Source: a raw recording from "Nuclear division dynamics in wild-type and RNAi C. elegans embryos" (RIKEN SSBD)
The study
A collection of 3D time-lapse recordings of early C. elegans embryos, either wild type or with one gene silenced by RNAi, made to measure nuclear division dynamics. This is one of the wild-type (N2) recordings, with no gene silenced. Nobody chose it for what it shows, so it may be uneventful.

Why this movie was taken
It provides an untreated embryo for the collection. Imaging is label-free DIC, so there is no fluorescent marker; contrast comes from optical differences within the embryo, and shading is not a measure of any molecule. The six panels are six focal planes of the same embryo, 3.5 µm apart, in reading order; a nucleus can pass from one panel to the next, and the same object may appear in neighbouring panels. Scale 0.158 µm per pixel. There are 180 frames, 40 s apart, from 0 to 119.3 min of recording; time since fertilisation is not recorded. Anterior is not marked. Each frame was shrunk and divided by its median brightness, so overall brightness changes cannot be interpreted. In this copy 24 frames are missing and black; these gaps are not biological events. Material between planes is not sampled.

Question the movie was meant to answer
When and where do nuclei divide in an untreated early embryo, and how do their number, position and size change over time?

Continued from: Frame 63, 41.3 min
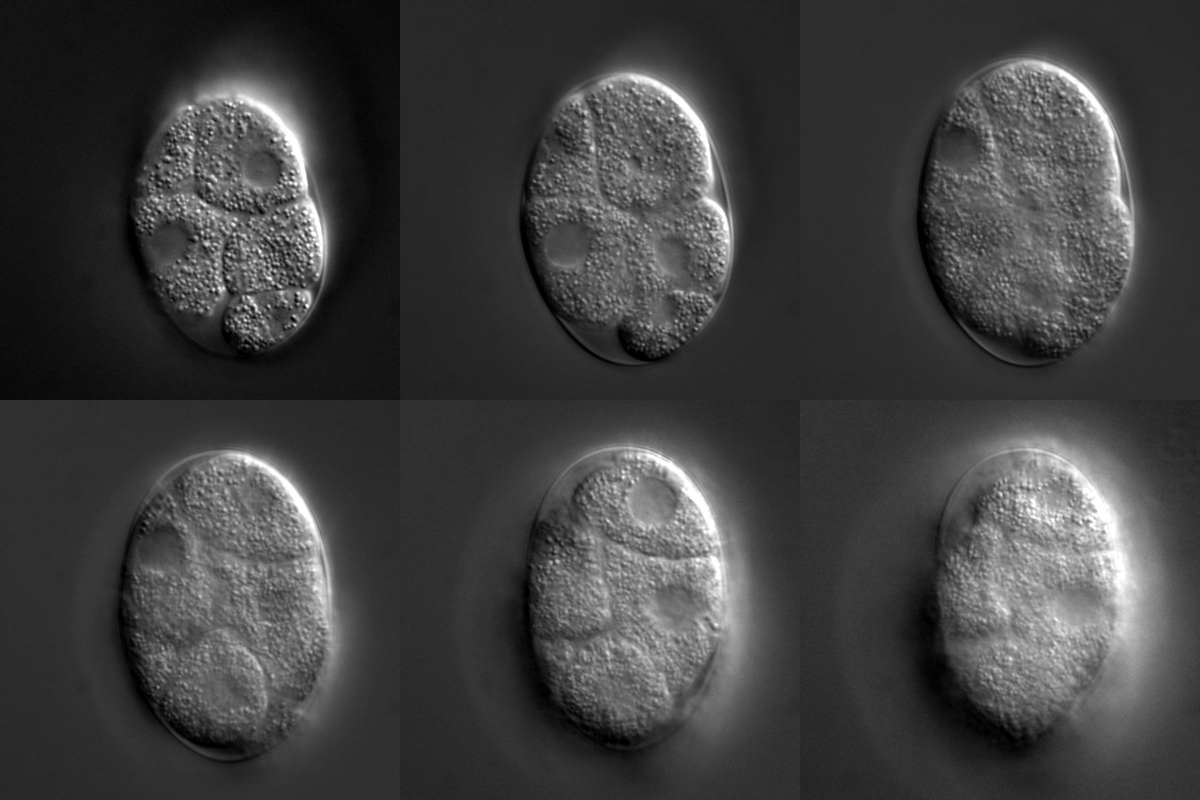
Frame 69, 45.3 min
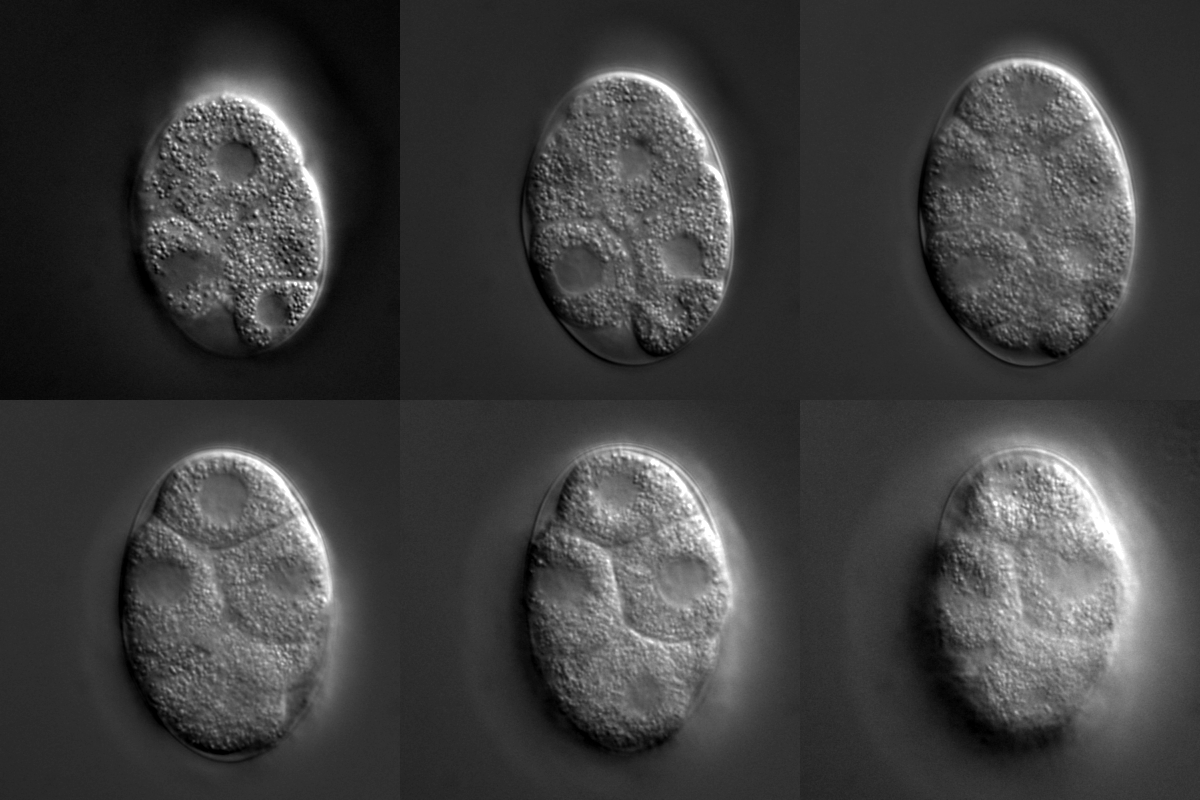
P2 has finished dividing, bringing the embryo to eight cells. The small posterior cell, probably the germline precursor P3, has a round, bounded nucleus by about 44.0 min. The larger, deeper cell, probably its sister C, shows one by 45.3 min. These re-formed nuclei support the earlier reading of late mitosis or cytokinesis. C also loses its rounded profile and flattens against its neighbours by about 42.7 min, as expected when cortical tension falls after division.

The four AB granddaughters, MS and E keep bounded nuclei, so I see no fourth-round envelope breakdown.

The cells also shift together inside the shell: ABar and ABpr nuclei move about 4 to 5 µm toward the posterior on the dorsal side, ABpl's moves about 4 µm toward the anterior, and MS moves from the ventral side toward the midline. Rolling about the long axis explains little of this, but a collective tilt of about 20°, mainly about the left-right axis, accounts for most of it and leaves about 2 µm per nucleus, less than the spacing between planes. The opposite shifts of ABar and ABpl therefore do not by themselves show that the cells exchange places, though chiral AB movements known from other work may drive part of the turn.

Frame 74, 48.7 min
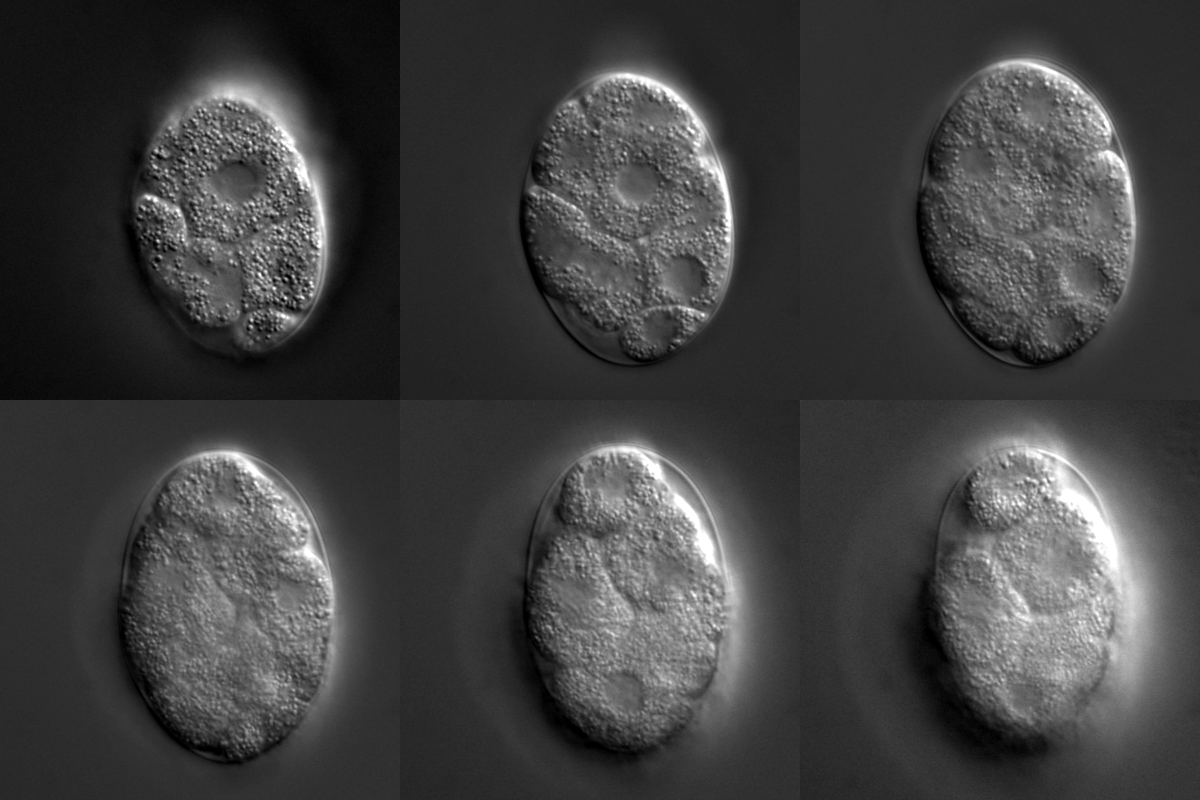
The four AB granddaughters enter their fourth-round mitosis nearly together, while MS, E, C and P3 remain outside mitosis. Their nuclei were still bounded at 46.0 min, but over about 46.7 to 48.0 min the outlines blur and give way to broader clear zones, indicating envelope breakdown. By 48.7 min ABpr has a long granule-poor region, probably an anaphase spindle, and its shallow surface is notched. ABal shows separate clear zones at different depths, suggesting a spindle running partly through the depth. I cannot confirm complete cleavage in any of the four, so the embryo is in transition from eight toward twelve cells.

AB surfaces also round up, especially around ABal, opening gaps beneath the shell; mitotic cortical tension probably drives this. Meanwhile MS, E, P3 and C retain round nuclei, consistent with their slower cycles. MS's nucleus moves posteriorly and P3's becomes deeper, probably as the dividing AB cells displace them, with some whole-embryo rolling.

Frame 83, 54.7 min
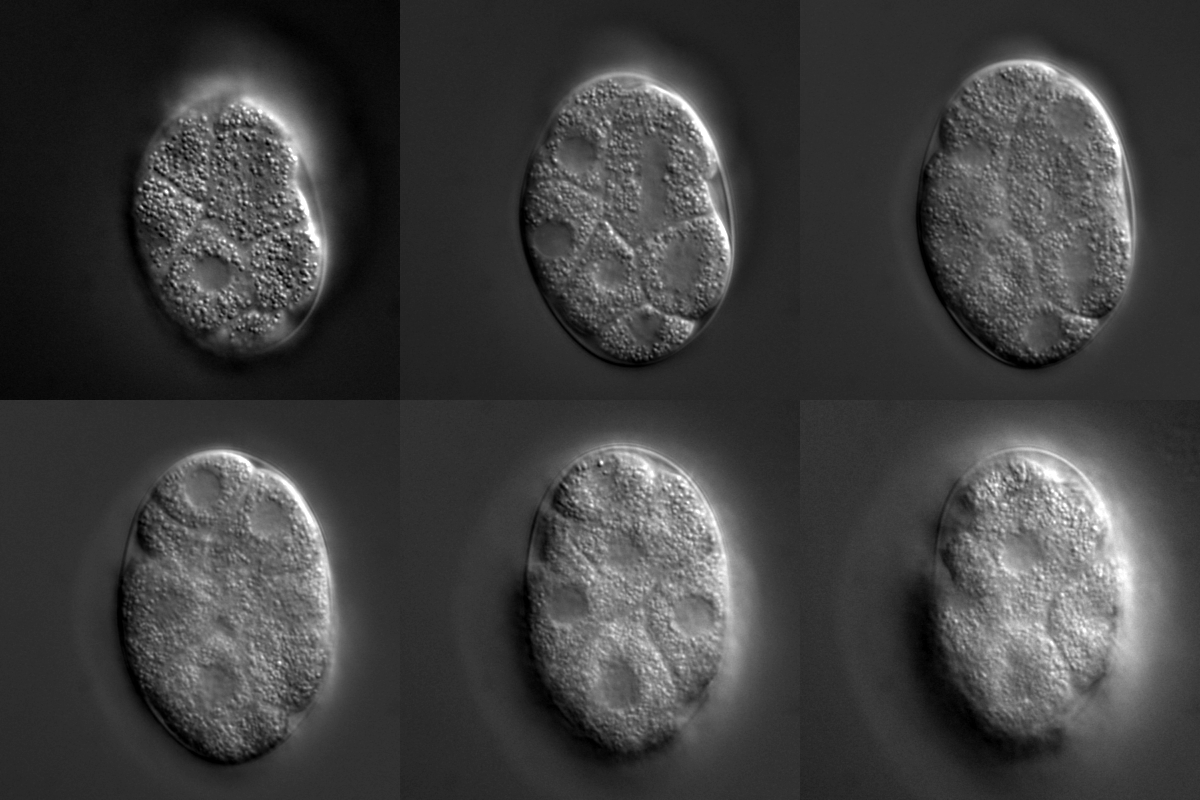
The AB lineage has finished its fourth-round division, bringing the embryo to a probable twelve-cell stage, and MS is now in mitosis. ABpr's spindle resolved quickly: a furrow cut in at 49.3 min, a boundary separated the daughters by 50.7 min, and both had crisp nuclei by 52.0 min. Around the embryo I can now count about eight bounded AB nuclei across the planes, plus MS, E, C and P3. The anterior AB cells flatten and largely fill the gap beneath the shell, as expected when mitotic tension relaxes.

MS's nucleus swells and softens in outline by 52.7 to 53.3 min, then becomes a long granule-poor region along the anterior-posterior axis by 54.7 min. Its envelope has therefore broken down and a spindle formed, probably nearing anaphase, though no furrow is visible. E follows closely: its nucleus enlarges and its edge now blurs, suggesting late prophase or very recent breakdown. C's nucleus has also grown but remains bounded, while smaller P3 keeps a compact nucleus, consistent with the slow germline cycle.

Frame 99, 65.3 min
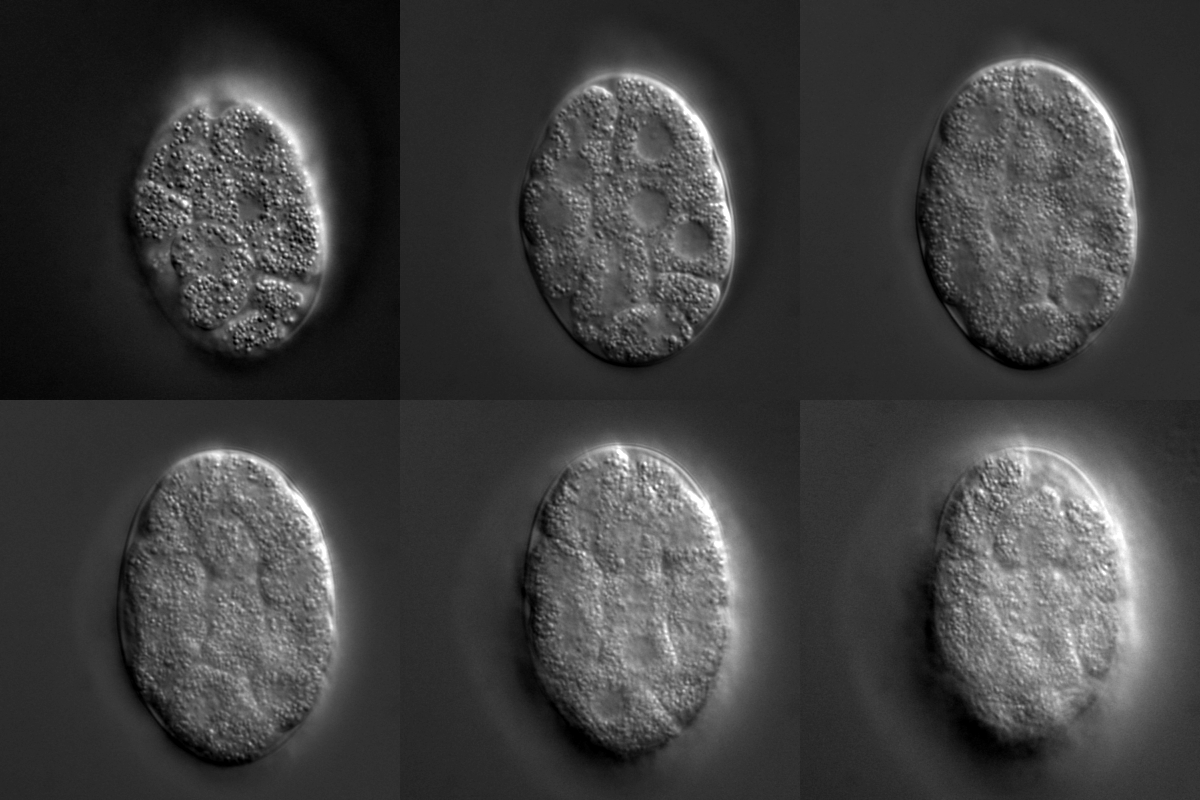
MS, E and C each divide, taking the embryo from twelve to a probable fifteen cells, and the AB lineage then enters its fifth round. MS was furrowing deeply from its ventral surface at 56.7 min, and by 60.0 min its anterior and posterior daughters had round nuclei, confirming the earlier spindle reading. E's nucleus was gone at 56.7 min; by 60.0 min a boundary separated Ea from Ep, both with re-formed nuclei. C's large nucleus disappeared between 56.7 and 60.0 min, and new boundaries and later two small nuclei suggest that it divided.

The AB nuclei swell, then soften from about 63.3 min. By 65.3 min most lack crisp edges, and a posterior ABpr daughter has a long granule-poor spindle region, so envelopes have broken down nearly synchronously. I see no completed AB cleavage. Both MS and both E nuclei remain bounded. P3's clear area has broadened and softened, perhaps in late prophase.

Ea and Ep remain near the ventral surface; their inward movement, which starts gastrulation in other work, is not yet evident.

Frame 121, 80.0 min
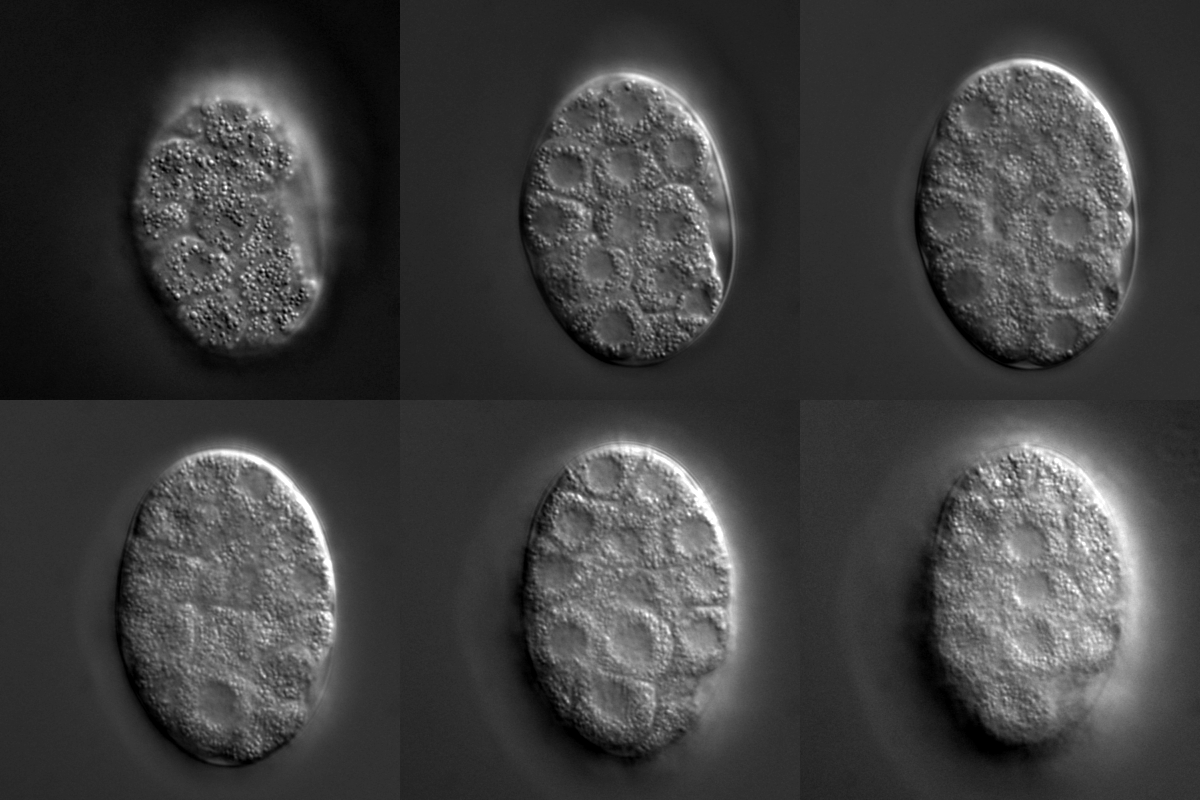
The embryo finishes its fifth AB round, its other founder lineages follow their own clocks, and gastrulation may be starting. AB envelopes re-form quickly: by 68.0 min many cells have boundaries and small round nuclei, which are still bounded at 80.0 min. P3's softened nuclear area is replaced by small posterior cells, including a rounded ventral one by 68.0 to 70.0 min, probably P4 and D. Between 70.0 and 77.3 min, large nuclei in the MS region give way to more, smaller ones, so MSa and MSp have probably divided. This would make about 26 cells, though I cannot count them all. Nuclei shrink as cleavage partitions a fixed volume without growth.

Two nuclei, probably Ea's and Ep's, now lie slightly deeper and farther from the ventral shell, where a gap persists from 77.3 to 80.0 min. This fits early ingression, which elsewhere uses myosin-driven apical constriction, but rolling or neighbouring divisions could contribute. Two large posterior nuclei in the deeper planes, probably C's daughters, remain bounded.

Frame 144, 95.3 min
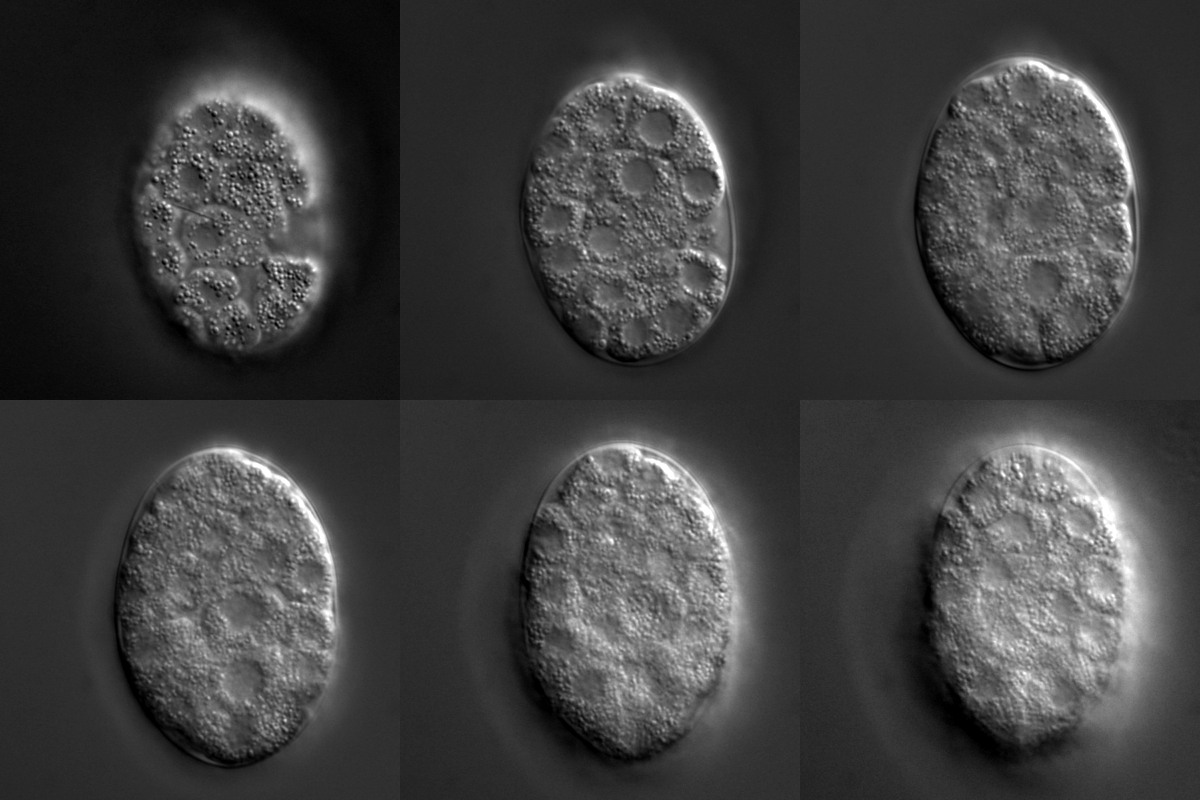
The AB lineage passes through its sixth division round, taking the embryo from about 26 to probably about 44 cells, which I cannot count directly. Many AB nuclei are bounded at 85.3 min. Dorsal cells in the shallow planes lose their outlines first or among the first: their nuclei become irregular by 88.0 min, and one forms a long granule-poor spindle zone by 88.7 min. Several deeper lateral nuclei stay bounded until about 89.3 min and go by 90.0 to 90.7 min. The round is therefore nearly synchronous, spread over about 2 to 3 min, and does not start in the deep cells. Small bounded nuclei return from 92.6 min, so a slow interphase ends in a rapid mitosis. The two large posterior nuclei have already given way to smaller ones by about 85 min, so C's daughters probably divided first. Several large nuclei, probably MS granddaughters, stay bounded throughout.

The probable Ea and Ep nuclei also remain undivided and move about 4 to 5 µm farther from the ventral shell between 80.7 and 95.3 min, into the embryo's core. Rounded neighbours fill much of the ventral gap, though a notch remains in the shallowest plane. This strengthens the case for ingression. In other work Ea and Ep cycle for about 40 to 42 min, against 22 to 24 min for the MS daughters (PMC4152275), which fits their long interphase here.

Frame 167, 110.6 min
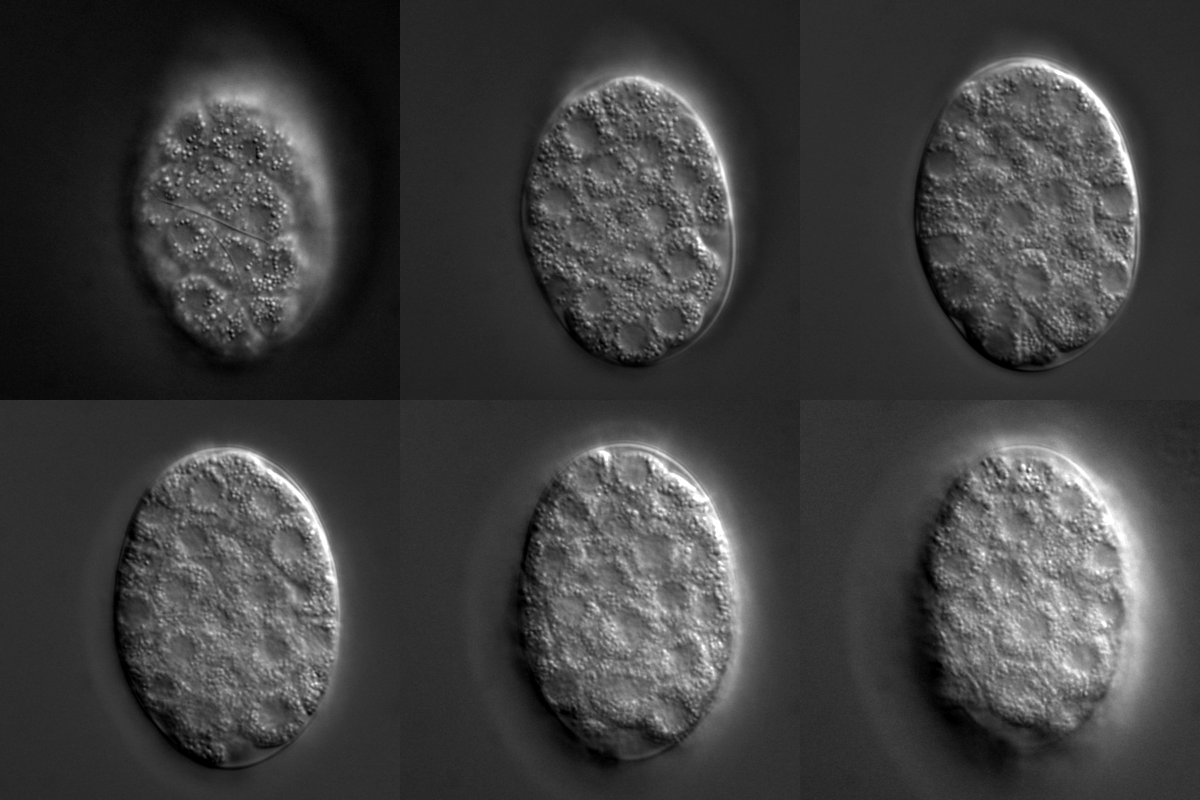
The AB cells are in interphase after their sixth round, while the E and MS lineages divide and the embryo's surface closes up. The probable Ea nucleus, still round at about 96 min, stretches into a transverse granule-poor band by 97.3 min and has become two clear zones by 99.3 min. The Ep nucleus also loses its outline by 98.7 min. Small round nuclei lie side by side in the core by 103.3 min, so E has probably gone from two to four cells, inside the embryo. That gives Ea and Ep a cycle of about 40 min, close to the 40 to 42 min reported elsewhere, where the delay depends on WEE-1.1 induced by P2 signalling rather than on ingression itself (PMC4152275).

The probable MS granddaughters follow: their nuclei soften and widen by 98.7 to 100.0 min, a long spindle-like zone of about 15 µm crosses one shallow cell at 102.0 min, and smaller nuclei are present by 104.0 min. The total is then probably around 50 cells.

Small bounded nuclei fill nearly all planes to 110.6 min, so the AB cells have gone about 18 min without an evident seventh round, fitting the gradual lengthening of their cycle. A shallow ventral cell bulges and rounds at about 102 min, then flattens by 105.3 min. The mid-ventral notch narrows and largely fills by 110.6 min, suggesting that neighbours spread over the ingressed cells; a posterior-ventral gap remains.

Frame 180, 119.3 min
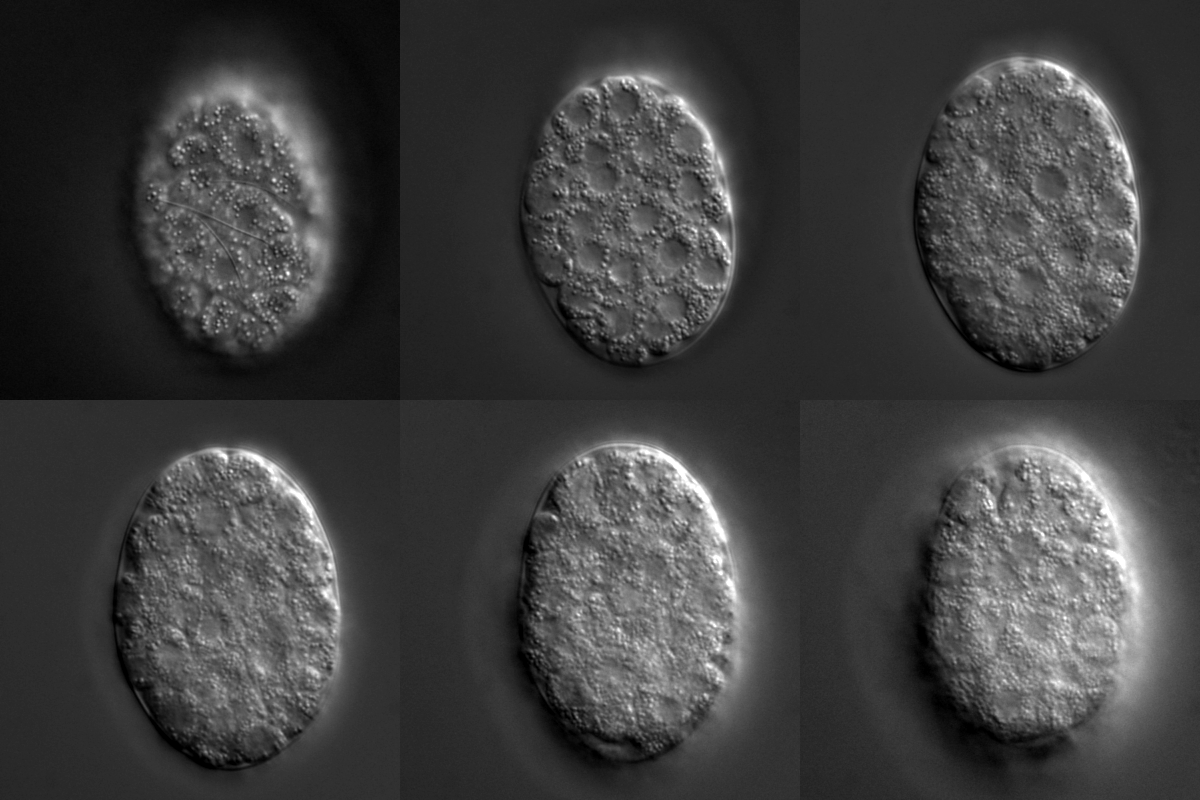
The embryo is in its seventh AB division round as the recording ends, and AB-region cells at both shallow and deep levels take part. Bounded nuclei still fill most planes at 112.0 to 113.3 min. In the shallow planes, dorsal nuclei swell and then lose their outlines between about 116.0 and 118.0 min; one stretches into a spindle zone about 13 µm long by 117.3 min and has become two clear zones by 118.7 min, so that cell has probably divided or nearly so. Deeper lateral nuclei fade over much the same time, about 115.3 to 117.3 min. The nuclei that stay round and crisp to 119.3 min lie mostly in the core and along the ventral side, where E and MS descendants and other slower cells are expected. Lineage therefore explains the pattern better than depth, although I cannot name each cell. Envelope breakdown comes roughly 27 min after the sixth round, compared with about 24 min for the one before, so the AB cycle is still lengthening.

Surface cells round up too: by 118.0 to 119.3 min the dorsal margin is scalloped in shallow as well as deep planes, probably from mitotic cortical tension and new furrows. A cleft between two deep posterior cells is open by 112.7 min, persists to about 116 min and then narrows, possibly a separate C- or D-lineage division. The embryo probably has a little over 50 cells, with the count rising.

